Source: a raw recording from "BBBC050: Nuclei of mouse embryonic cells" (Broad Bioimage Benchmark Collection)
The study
The dataset holds 3D fluorescence time-lapses of 15 live early mouse embryos, imaged from the fertilized egg towards the blastocyst, and was published as a benchmark for nucleus segmentation. Eleven embryos carry H2B-mRFP1 and four H2B-mCherry; 'train' and 'test' name these two sets, not treatments.

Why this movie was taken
It is one of the four H2B-mCherry embryos, not chosen for any particular event. One embryo is shown, with no recorded treatment or stimulus. Grey is histone H2B-mCherry, which marks chromatin, including that of any polar bodies; cell outlines are not labelled. CV1000 microscope, 20x oil lens. Each frame is a maximum projection of 51 planes 2.0 µm apart, so nuclei at different depths can overlap. Field 94 x 96 µm, 0.2 µm per pixel (0.8 µm raw, enlarged 4x). There are 11 frames, 8 h 20 min apart, from 0 to 83 h 20 min after imaging began; times are inferred from file names and the stated 10 min interval. Only every 50th time point is archived, so divisions and movements can fall between frames and single nuclei cannot be tracked reliably. Time since fertilization is unknown. Light smoothing, fixed contrast, gamma 0.55 (brightest spots clip); no registration or bleaching correction.

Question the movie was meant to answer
How do the number, size, brightness, shape and arrangement of the chromatin-labelled objects in this embryo compare from frame to frame?

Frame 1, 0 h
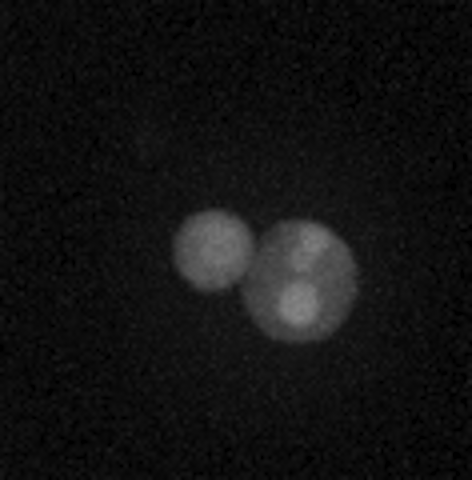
This is an early mouse embryo, probably a one-cell zygote, in which H2B-mCherry incorporated into nucleosomes reports where the chromatin is and how tightly it is packed. After fertilization, the maternal and paternal genomes are normally each enclosed in their own pronucleus. Both replicate, approach each other and enter the first mitosis, where the two chromosome sets are brought together. Cleavage then partitions the egg without overall growth, so nuclei multiply and shrink towards the blastocyst. Sampling every 8 h 20 min captures stages of that sequence but will miss most mitoses.

The embryo now appears to be in pronuclear interphase: two large, smooth, round nuclei, about 16 and 23 µm across, lie side by side with diffuse label, as expected of decondensed chromatin inside intact envelopes. No condensed chromosomes are visible. The paternal pronucleus is usually the larger in mouse, but nothing here identifies parental origin. Their size and apparent contact suggest they are well grown and close together, although projection could exaggerate the contact.

Two brighter bodies, one round and about 8 µm across, one irregular, overlap the larger nucleus. They may be polar-body chromatin above or below it. However, all three sibling embryos also show a bright round body over a pronucleus at this time, which chance overlap explains poorly, so dense chromatin inside the pronucleus is a serious alternative. A third, very faint body lies apart from both pronuclei and is a clearer polar-body candidate.

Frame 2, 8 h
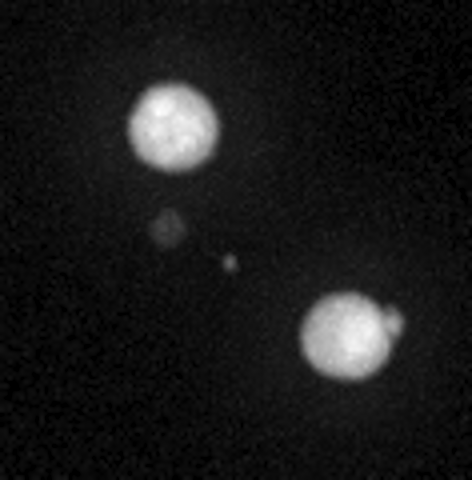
The zygote has most likely completed its first mitosis: two rounded nuclei of nearly equal size, each about 18 µm across, now lie roughly 54 µm apart, as expected of sister nuclei in two blastomeres. The division fell between frames, and cell borders are unlabelled, so cleavage is inferred. Both nuclei have smooth outlines and no separate chromosomes, so they are in interphase. Brighter internal patches suggest uneven chromatin packing, although depth overlap contributes.

H2B-mCherry is about four to seven times brighter in both than in the two pronuclei. Each daughter would package both parental genomes in a nucleus smaller than the larger pronucleus, but continued reporter synthesis and incorporation probably account for much of the rise.

Three small bodies are visible: a faint one about 7 µm wide, a 3 µm dot near the midplane between the nuclei, and one abutting a nucleus. They could be polar-body chromatin, fragments, or micronuclei from missegregated chromosomes. The faint one is probably the very faint body already apart from the pronuclei at 0 h, so it has brightened along with the nuclei. Neither brighter body that overlapped the larger pronucleus has a certain counterpart; they may be hidden over a nucleus, be the abutting body, or have been chromatin inside the pronucleus.

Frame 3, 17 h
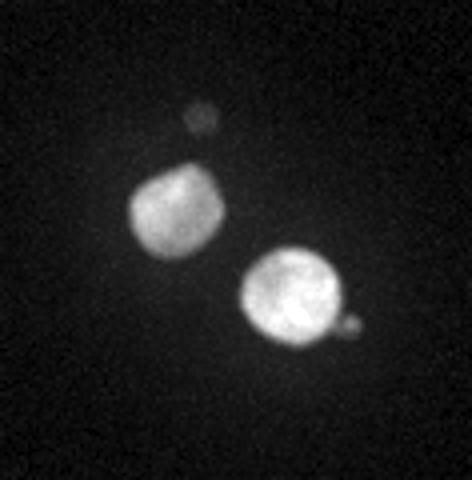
The embryo most likely remains at the two-cell stage: two large interphase nuclei persist, without condensed chromosomes, and neither has been replaced by smaller daughters. In mouse, this long second cycle includes the major wave of zygotic genome activation and an extended G2. The nuclei have grown slightly, from about 18 to 19–20 µm, consistent with continued import and DNA replication, though H2B cannot identify the cycle phase.

Their projected separation has halved to about 28 µm. The embryo has probably rotated so that the blastomeres sit at more different depths, since the faint 7 µm body has also shifted, to the outer side of the dimmer nucleus; nuclear migration towards the shared cell contact is an alternative. Depth-dependent signal loss could make one nucleus dimmer, as could unequal H2B-mCherry content. That nucleus is also angular, with one flattened side, perhaps from cytoskeletal pressure.

The small body beside the brighter nucleus now lies about 13 µm from that nucleus's centre, against about 9 µm before, and is joined to it only by a faint bridge. It remains compatible with a micronucleus in the cytoplasm or a polar body. The 3 µm dot is lost or hidden.

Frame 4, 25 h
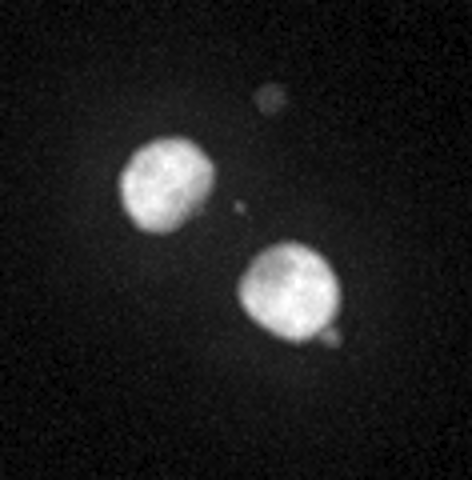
The embryo is probably still at the two-cell stage, late in its second cycle: two nuclei about 19 and 20 µm across persist, with no condensed chromosomes. Two nuclei were already present at 8 h, so this interphase has probably lasted at least 16 h 40 min, which fits the long G2 known in mouse two-cell embryos. Nuclear growth has nearly stopped, perhaps because import and chromatin expansion have levelled off.

The nuclei now nearly match in H2B-mCherry brightness, which weakens the idea that one had inherited less reporter; depth probably explains much of the earlier difference, though later incorporation could contribute. Both have dimmer patches on the sides facing each other, possibly nucleolar regions that exclude histone, or simply thinner chromatin.

The faint 7 µm body, probably a polar body, has shifted about 14 µm, suggesting rotation or drifting within the zona. A 3 µm dot again lies between the nuclei, so the earlier one may have been hidden. A small body still abuts one nucleus, keeping a micronucleus possible.

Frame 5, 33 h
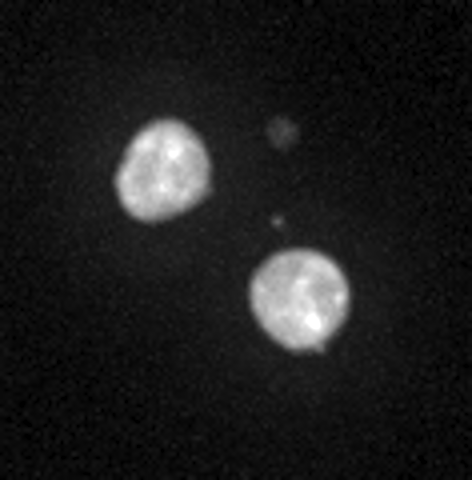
The embryo has probably remained in its second interphase and has not cleaved: two nuclei about 20 µm across persist, with smooth outlines and no separate chromosomes. Since both were present at 8 h, that interphase has probably lasted at least 25 h. This is longer than the roughly 20 h usual for mouse two-cell embryos; in one staged series, first-mitosis prophase fell at 30 h and early four-cell embryos at 53 h after hCG [PMC3517311]. All three sibling embryos imaged alike have also entered or finished second mitosis by now. Delay or a two-cell block is therefore possible, and the earlier reading of an ordinary long G2 is less secure.

Chromatin organization has changed. H2B-mCherry is dimmer through most of both nuclei, but bright foci and strands now stand out. Pericentromeric heterochromatin is known to condense into patches late in the two-cell stage, on the way to chromocentres [PMC3517311], which could explain the foci; early prophase condensation is an alternative. The brightest focus, about 4 µm across, could be such chromatin or a dense separate body projected over the nucleus. The formerly abutting body was only about a third as bright, so it explains the focus only if it has condensed; a small protrusion still marks that margin. Bleaching or reduced reporter supply could explain the general dimming.

The nuclei have moved slightly apart, and the faint body and 3 µm dot have shifted 7–8 µm, perhaps through modest rotation.

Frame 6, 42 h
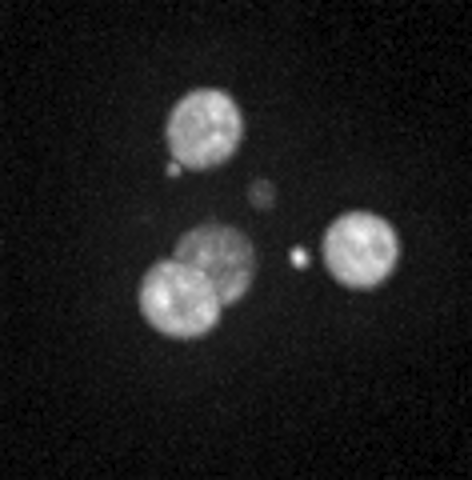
The embryo has most likely completed its second cleavage and reached the four-cell stage. Four rounded nuclei, each about 15–16 µm across, replace the two of about 20 µm. Both blastomeres therefore divided within the same 8 h 20 min gap, and all four daughters are back in interphase, with no condensed chromosomes. This rules out the permanent two-cell block raised at 33 h, though the preceding interphase still looks long. Each nucleus has about half its predecessor's volume, as expected when cleavage splits a fixed cytoplasm and nuclear size scales with cell size.

One nucleus is dimmer and overlaps a brighter one. It is probably deeper in a roughly tetrahedral embryo, though lower H2B-mCherry content is possible.

A bright, compact 4 µm body now lies apart from any nucleus. If it is the brightest focus seen at 33 h, that focus was probably overlapping polar-body chromatin rather than a chromocentre or micronucleus. The faint body persists. A 3 µm dot abuts another nucleus, but it is about twice as bright as the earlier dot, which had kept a steady signal whenever visible, so it may be a different body.

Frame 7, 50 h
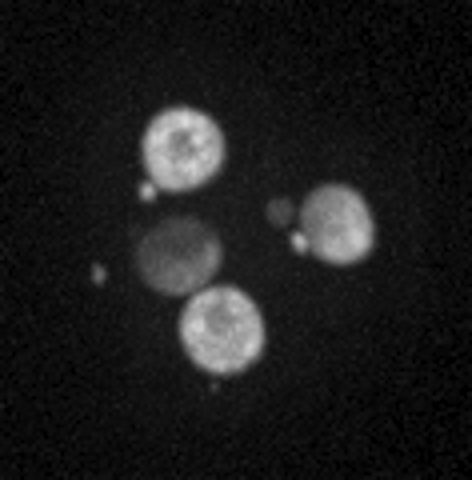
The embryo is most likely still at the four-cell stage, in interphase: four rounded nuclei persist, with no condensed chromosomes. One interval without division is unremarkable, since the four-cell cycle usually lasts about 10–12 h in mouse. The nuclei are mostly slightly larger, about 16–17 µm, consistent with continued import and possibly replication. Two bright nuclei show pronounced central dim areas, probably where maturing nucleoli exclude chromatin.

The formerly overlapping pair has separated in projection, suggesting that blastomeres or the whole embryo shifted. The dimmest nucleus now has a gradient across it, and another nucleus has become dimmer and smoother. Both lose fine texture, which favours light loss with depth over low H2B-mCherry content.

The small body beside one bright nucleus appears to have moved with it by 6–7 µm, keeping its place to within about 1 µm, which makes a micronucleus more plausible there. The compact body now abuts the nucleus that dimmed, and its own signal has fallen by a similar share, as expected if both now lie deeper. Two extra specks are visible, perhaps chromatin fragments previously hidden behind nuclei or newly formed; fragmentation is not shown.

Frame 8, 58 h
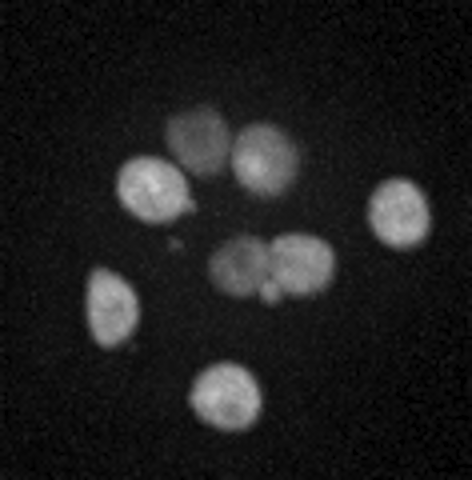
The embryo has most likely completed its third cleavage and reached the eight-cell stage. Eight nuclei, mostly 12–14 µm across, replace four of about 16–17 µm, so all four blastomeres divided within this gap. No condensed chromosomes are visible, so the daughters appear to be back in interphase. Each nucleus has roughly half its predecessor's volume, again as expected of cleavage without growth. The four-cell interphase fits the normal range, so the slow second cycle did not stall later development.

The nuclei now spread over about 68 µm rather than 53 µm, probably because spindles carried daughters apart, with rotation contributing. One nucleus is teardrop-shaped, perhaps from cytoskeletal pressure or incomplete rounding after mitosis. Whether compaction has begun cannot be judged without cell outlines. The dimmer nuclei probably lie deeper.

A 4–5 µm body sits between two overlapping nuclei, perhaps the earlier compact body. Another nucleus bears a small protrusion, compatible with a micronucleus, bleb or overlapping fragment. The faint 7 µm body is hidden or lost.

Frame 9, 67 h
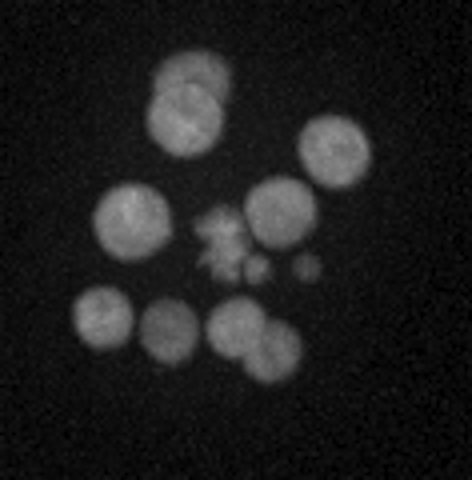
The embryo is passing through its fourth cleavage, and its blastomeres have fallen out of step. Five large nuclei, about 14–15 µm across, are probably those of undivided eight-cell blastomeres; four smaller ones, about 12 µm, are probably daughters of two that divided. Together with one irregular chromatin mass that makes about ten cells, and 5 + 2 + 1 accounts for all eight parents. The small nuclei have about half the volume of the large, as cleavage predicts.

The mass, about 10 by 15 µm with jagged projections, is probably condensed chromosomes in prometaphase, after envelope breakdown and before tight alignment: the first mitosis caught here. It is not brighter than interphase nuclei, perhaps because of depth, and a collapsing nucleus is less likely but possible.

Two rounded 5 µm bodies lie nearby, perhaps the compact and faint bodies seen earlier; lagging or fragmented chromatin is an alternative. H2B-mCherry has dimmed in most nuclei, through bleaching, reporter dilution or chromatin expansion.

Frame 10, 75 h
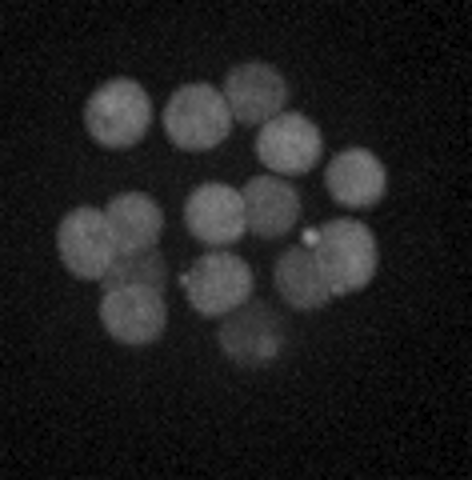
The embryo has probably finished its fourth cleavage and is at or near the 16-cell stage. At least 15 rounded nuclei are visible, and none shows condensed chromosomes. A sixteenth could be hidden, perhaps behind the elongated nucleus, about 12 by 15 µm, beside the brightest small body; that nucleus could instead belong to one undivided eight-cell blastomere. The jagged mass is gone, and the count favours a completed mitosis over the collapsing nucleus considered at 67 h.

Nuclei are now mostly 12–13 µm, without the earlier two size classes, probably because late dividers have halved their nuclei while early daughters regrew theirs. In mouse, this division begins separating inner from outer cells, but projection cannot assign either position, and no blastocoel is evident.

H2B-mCherry is dimmer again, consistent with bleaching or dilution outpacing synthesis; depth probably explains the faintest nuclei. A bright 3–4 µm body and a roughly 2 µm dot lie against nuclei, so polar-body remnants, fragments and micronuclei all remain possible.

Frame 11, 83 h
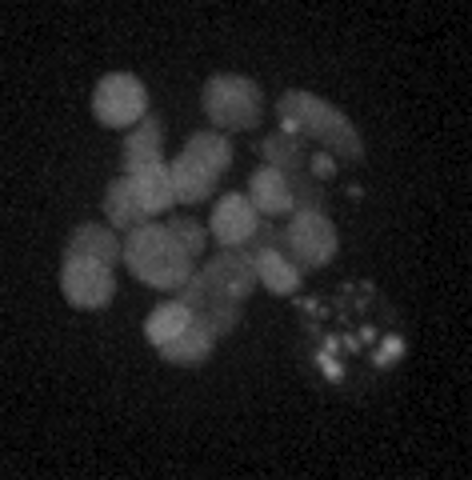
The embryo is probably partway through its fifth cleavage, heading from the morula towards the blastocyst, and appears to be losing a cell. About 20 or more nuclei now overlap, and the small ones, about 9 µm across, beside others of 11–14 µm suggest daughters mixed with undivided 16-cell blastomeres. Overlap makes the exact count uncertain.

At one edge, the chromatin of probably a single cell has broken into bright clumps and specks within a faint haze about 20 µm wide. Scattered fragments of unequal size fit apoptotic karyorrhexis or death after failed mitosis. Because the two brightest clumps lie about 12 µm apart, a disordered anaphase is also possible.

One outer nucleus, about 20 µm long, is curved and flattened along the margin, as in trophectoderm cells stretching over the surface. That hints at outer-cell differentiation, but two overlapping nuclei could look similar and no blastocoel is evident. The other small bodies could be polar-body remnants, micronuclei or apoptotic debris.

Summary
Cleavage divides a mouse egg without overall growth, so each mitosis shares a fixed cytoplasm among more, smaller nuclei; H2B-mCherry shows their chromatin. At 0 h the embryo was probably a zygote with two pronuclei. By 8 h two near-equal nuclei, now far apart, implied the first cleavage. They enlarged slightly from about 18 to 20 µm and persisted to 33 h, when chromatin looked more focal. By 42 h both blastomeres had divided into four cells, still four at 50 h; eight followed by 58 h. At 67 h the fourth cleavage was asynchronous: large nuclei of probably undivided cells accompanied smaller daughter nuclei and one probable prometaphase. At least 15 nuclei were visible at 75 h and about 20 or more at 83 h, consistent with a fifth cleavage under way. By then one cell's chromatin had apparently fragmented. No blastocoel was evident, and inner and outer lineages could not be assigned.

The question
The movie answers this partly. Main nuclei number two from 0 to 33 h, four at 42 and 50 h, eight at 58 h and nine plus a condensed mass at 67 h; overlap makes 75 and 83 h estimates. Pronuclei of 16 and 23 µm give way to nuclei of 18–20, then 15–17, 12–14 and finally 9–14 µm, with regrowth between divisions. H2B-mCherry rises about four- to sevenfold by 8 h and later declines, although depth and bleaching confound its amount. Nuclei are mostly round until 83 h, when one is flattened and one cell's chromatin is in clumps. They spread from a pair into a cluster. Small bodies cannot be reliably identified or tracked.

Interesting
First, the two-cell interphase probably lasted at least 25 h (8–33 h), longer than the roughly 20 h usual in mouse; staged embryos went from first-mitosis prophase at 30 h to early four-cell at 53 h after hCG [PMC3517311]. All three sibling embryos had entered or finished second mitosis by 33 h, so this embryo was late even under the same imaging. Embryo-specific culture stress or light damage, or delayed genome activation, could explain it. I am fairly confident of the duration, not the cause. The 10 min series, unimaged siblings and a replication marker such as PCNA would test it.

Second, the scattered clumps at 83 h suggest apoptosis or failed mitosis. Fragmentation is clear; the cause is uncertain, with disordered anaphase possible. Intervening frames, caspase-3 or TUNEL staining and a membrane label could distinguish these and show whether the cell was extruded.

Third, a small body stayed near one nucleus from 8 to 25 h, though at varying distance, and one beside another nucleus moved with it by 6–7 µm between 42 and 50 h. Either could be a micronucleus from missegregated chromosomes, but polar-body overlap makes my confidence low. Single z-planes, lamin and membrane labels, and tracking through mitosis would test it.

